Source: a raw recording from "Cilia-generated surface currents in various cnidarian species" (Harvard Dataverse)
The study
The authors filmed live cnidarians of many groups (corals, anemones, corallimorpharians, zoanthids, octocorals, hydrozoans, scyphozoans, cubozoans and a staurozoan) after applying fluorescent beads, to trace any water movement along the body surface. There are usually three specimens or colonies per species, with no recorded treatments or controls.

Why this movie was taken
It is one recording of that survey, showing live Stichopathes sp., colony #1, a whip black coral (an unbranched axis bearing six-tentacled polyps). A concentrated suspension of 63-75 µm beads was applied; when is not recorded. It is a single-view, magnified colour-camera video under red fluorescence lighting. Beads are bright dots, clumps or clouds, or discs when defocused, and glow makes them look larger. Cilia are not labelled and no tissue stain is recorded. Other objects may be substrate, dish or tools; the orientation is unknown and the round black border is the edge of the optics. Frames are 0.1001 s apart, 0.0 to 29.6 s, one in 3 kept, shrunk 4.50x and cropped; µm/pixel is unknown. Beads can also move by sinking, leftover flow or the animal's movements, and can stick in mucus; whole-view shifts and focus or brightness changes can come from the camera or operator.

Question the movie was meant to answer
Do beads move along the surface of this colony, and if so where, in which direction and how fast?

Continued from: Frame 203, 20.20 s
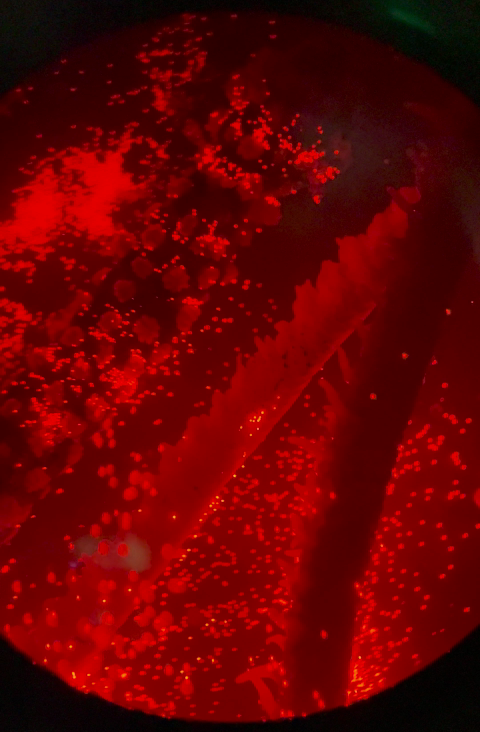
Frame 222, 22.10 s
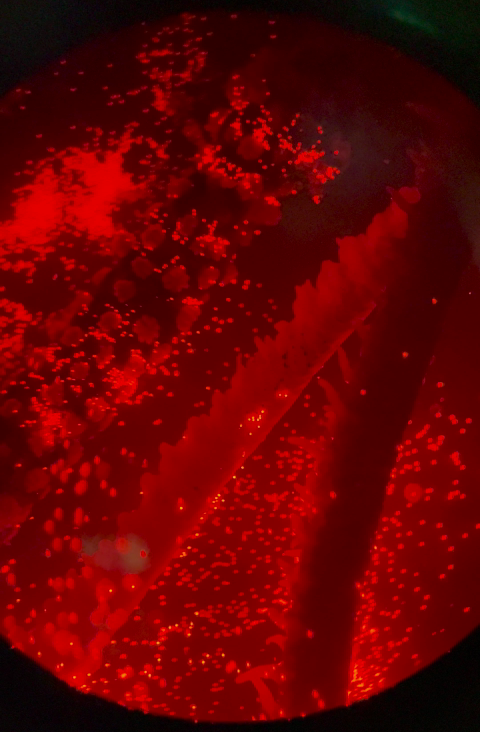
Creep on the lower pale band involves several beads on its face as well as those near the smooth edge, so whatever drives it acts over an area. Three sharp beads move by similar small steps, obliquely toward the junction and against the sideways drift of the discs; the most conspicuous one covers about a quarter of a passing disc's distance. If the band is tissue, a patch of beating cilia or a sheet of moving mucus could carry them together, but slow backflow or mirrored motion is not excluded. Nearer the junction, most of the cluster moves much less but still the same way.

A large disc sweeps in toward the bare flank, covering roughly four times the distance of small beads drifting over the axis, which again fits layered flow. More sharp beads emerge on the polyp side, at the time expected of those that vanished behind the axis.

At the forked projection, small beads now move outward over the tentacle toward its tip, more slowly than the open drift. In this genus, ciliary flow rises toward the mouth and spreads out along the tentacles, with counter-rotating vortices between polyps (PMC13319206), so the earlier inward bead and these outward ones fit polyp cilia. The held bead stays put, and no tentacle bends.

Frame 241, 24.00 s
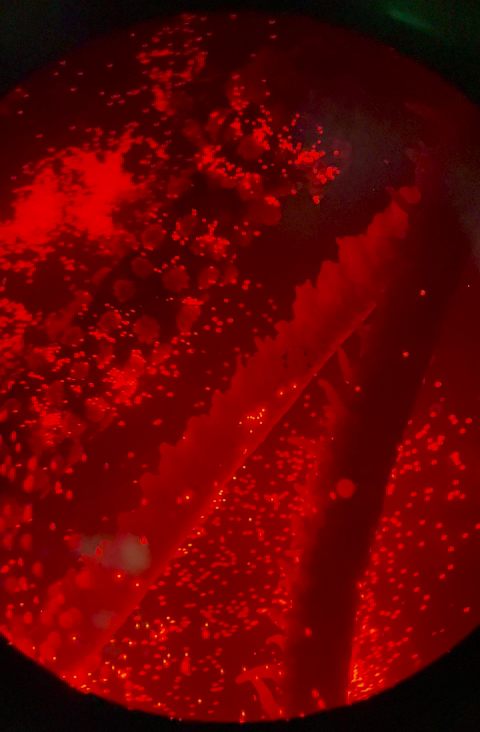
Two layers of motion continue, and the contrast between them is sharp. In open water, the large disc crosses the bare flank and reaches the middle of the axis at a nearly constant pace, neither slowing nor turning at the edge, so axis tissue is probably not capturing or steering it. A small bead higher over the axis covers only about a quarter of that distance, while the held bead stays fixed.

On the lower pale band, two sharp beads on the face advance smoothly toward the junction, covering roughly a fifth to a quarter of the disc's distance, while a close neighbour hardly moves. If the band is tissue, uneven cilia or patches of mucus could explain this; slow backflow or mirrored motion still could too. Farther along, one of two adjacent beads has pulled ahead, and most of the tight cluster nearby creeps the same way, far more slowly.

The forked projection keeps its shape, but small beads slide outward along its upper margin and over its surface toward the tip, at a tenth to a fifth of the large disc's speed. Their paths follow the tentacle, as tentacle cilia could carry them, though slowed drift beside it would run the same way. No capture is visible.

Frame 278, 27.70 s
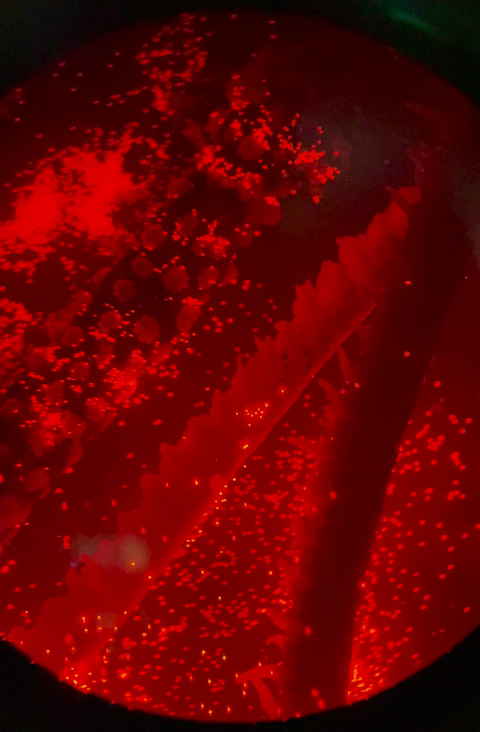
Creep on the lower pale band continues, and open water now crosses that same stretch in the opposite sideways direction. Three sharp beads on the face advance smoothly toward the junction, one mainly along the band and another more obliquely, each covering roughly a sixth of the large disc's distance. That smooth pace would fit continuous ciliary or mucus transport if the band is tissue, though backflow or mirrored motion remains possible.

Other sharp beads drift from the gap across the smooth edge onto the band without turning along it. Sharp focus alone is therefore weak evidence of contact; the case for surface transport rests on the creeping beads' slow, separate path.

The large disc has left the axis, passed the polyp-bearing flank uncaptured and reached the band's edge, while a small bead higher on the axis moves only about a seventh as far. The held bead stays put, but most of the cluster nearer the junction still creeps forward, at about a twentieth of the disc's speed.

At the forked projection, beads keep sliding outward along the tentacle, one now near its tip. The tentacle holds its posture, so this looks like transport along the polyp and not prey capture.

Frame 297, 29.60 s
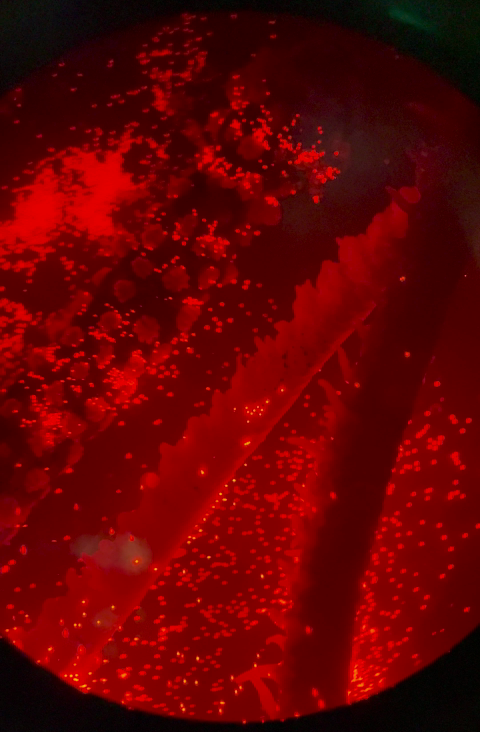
Two layers of movement pass each other directly at the end of the movie. In open water, the large disc crosses the pale band to its saw-edge at a steady pace, passing over a sharp bead on the band's face. That bead keeps advancing obliquely toward the junction, covering about a fifth of the disc's distance with no visible deflection, so the two probably lie at different depths. Ciliary or mucus transport would explain this steady opposite path if the band is tissue; slow backflow or mirrored motion still fits.

The creep is not one coherent stream. A bead at the band's smooth edge also advances, its neighbour on the face barely moves, the cluster nearer the junction creeps very slowly, and some sharp beads farther down drift with the disc instead.

The held bead stays put, and the tentacles neither bend nor visibly capture a bead, although small beads still slide outward along the forked one. The movie therefore shows clear drift across the colony, persistent but uneven creep along the band, and slow bead movement around one polyp, but no sustained surface current along the dark axis.

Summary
Stichopathes is a whip of horny skeleton sheathed in thin tissue, with polyps on one side only. Its tentacles and the tissue between polyps are ciliated (PMC13319206). From 3.7 s, open water carried large defocused beads over the dark axis from its bare flank. They passed the polyp-bearing flank around 8-10 s and continued over the pale band until about 20 s. Another disc repeated that crossing from 22.1 to 29.6 s. Sharp beads in another layer reached the bare flank and vanished there, mostly at 13-20 s; similar beads emerged on the polyp side some 5 s later, so water probably also passed behind the axis.

A slower creep toward the junction ran along the pale band's smooth edge and face throughout, from 0.0 to 29.6 s. Around one forked polyp on the axis, beads moved inward between tentacles and later outward along one. The bead over the upper axis barely moved, and two small beads stopped at the lower bare flank by about 15 s. Tentacles kept their posture, and no capture was visible.

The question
The movie answers it in large part. The discs only report open-water drift. Surface-like movement is on the pale band: most edge beads advanced toward the junction in every interval, usually at a tenth to a third of disc speed, and one briefly reached about two-thirds. Two beads that drifted in from the gap turned at the edge and joined this stream, at about 7 and 13 s. In another recording of this colony, beads also run along this edge toward the junction. In colonies 2 and 3 they move one way along a similar band, though there the drift runs partly the same way. The band resembles a stretch of whip, with teeth like contracted polyps on one side, and published Stichopathes recordings show strong ciliary flow toward the tip along the polyp-free side (PMC13319206). Ciliary transport is therefore the leading explanation, but cilia were not seen, and backflow or a reflection is not excluded. Which way the tip lies, and the scale, are unknown. No sustained current along the dark axis is evident.

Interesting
First, drifting beads make a hairpin turn at the band's smooth edge. A thin ciliary current under open-water drift would do this. I am confident of the turn, moderately confident of the cause. Bead tracking in still water, before and after reversible ciliary inhibition, would test it.

Second, beads near the forked polyp moved in toward the axis against the drift at about 0-7 and 15-21 s, then others slid outward along the tentacle from about 21 s. This resembles the vortices reported between Stichopathes polyps (PMC13319206), with flow toward the mouth and out along tentacles; I am fairly sure of the paths, less of the cause, since a wake could contribute. Close-up tracking around single polyps with cilia active and inhibited would separate these.

Third, neighbouring beads on the band creep at very different rates, and the cluster spreads from the edge onto the face. Patchy mucus, uneven cilia or differing height above the surface could each explain it. Depth-resolved tracking with stained mucus would tell them apart.

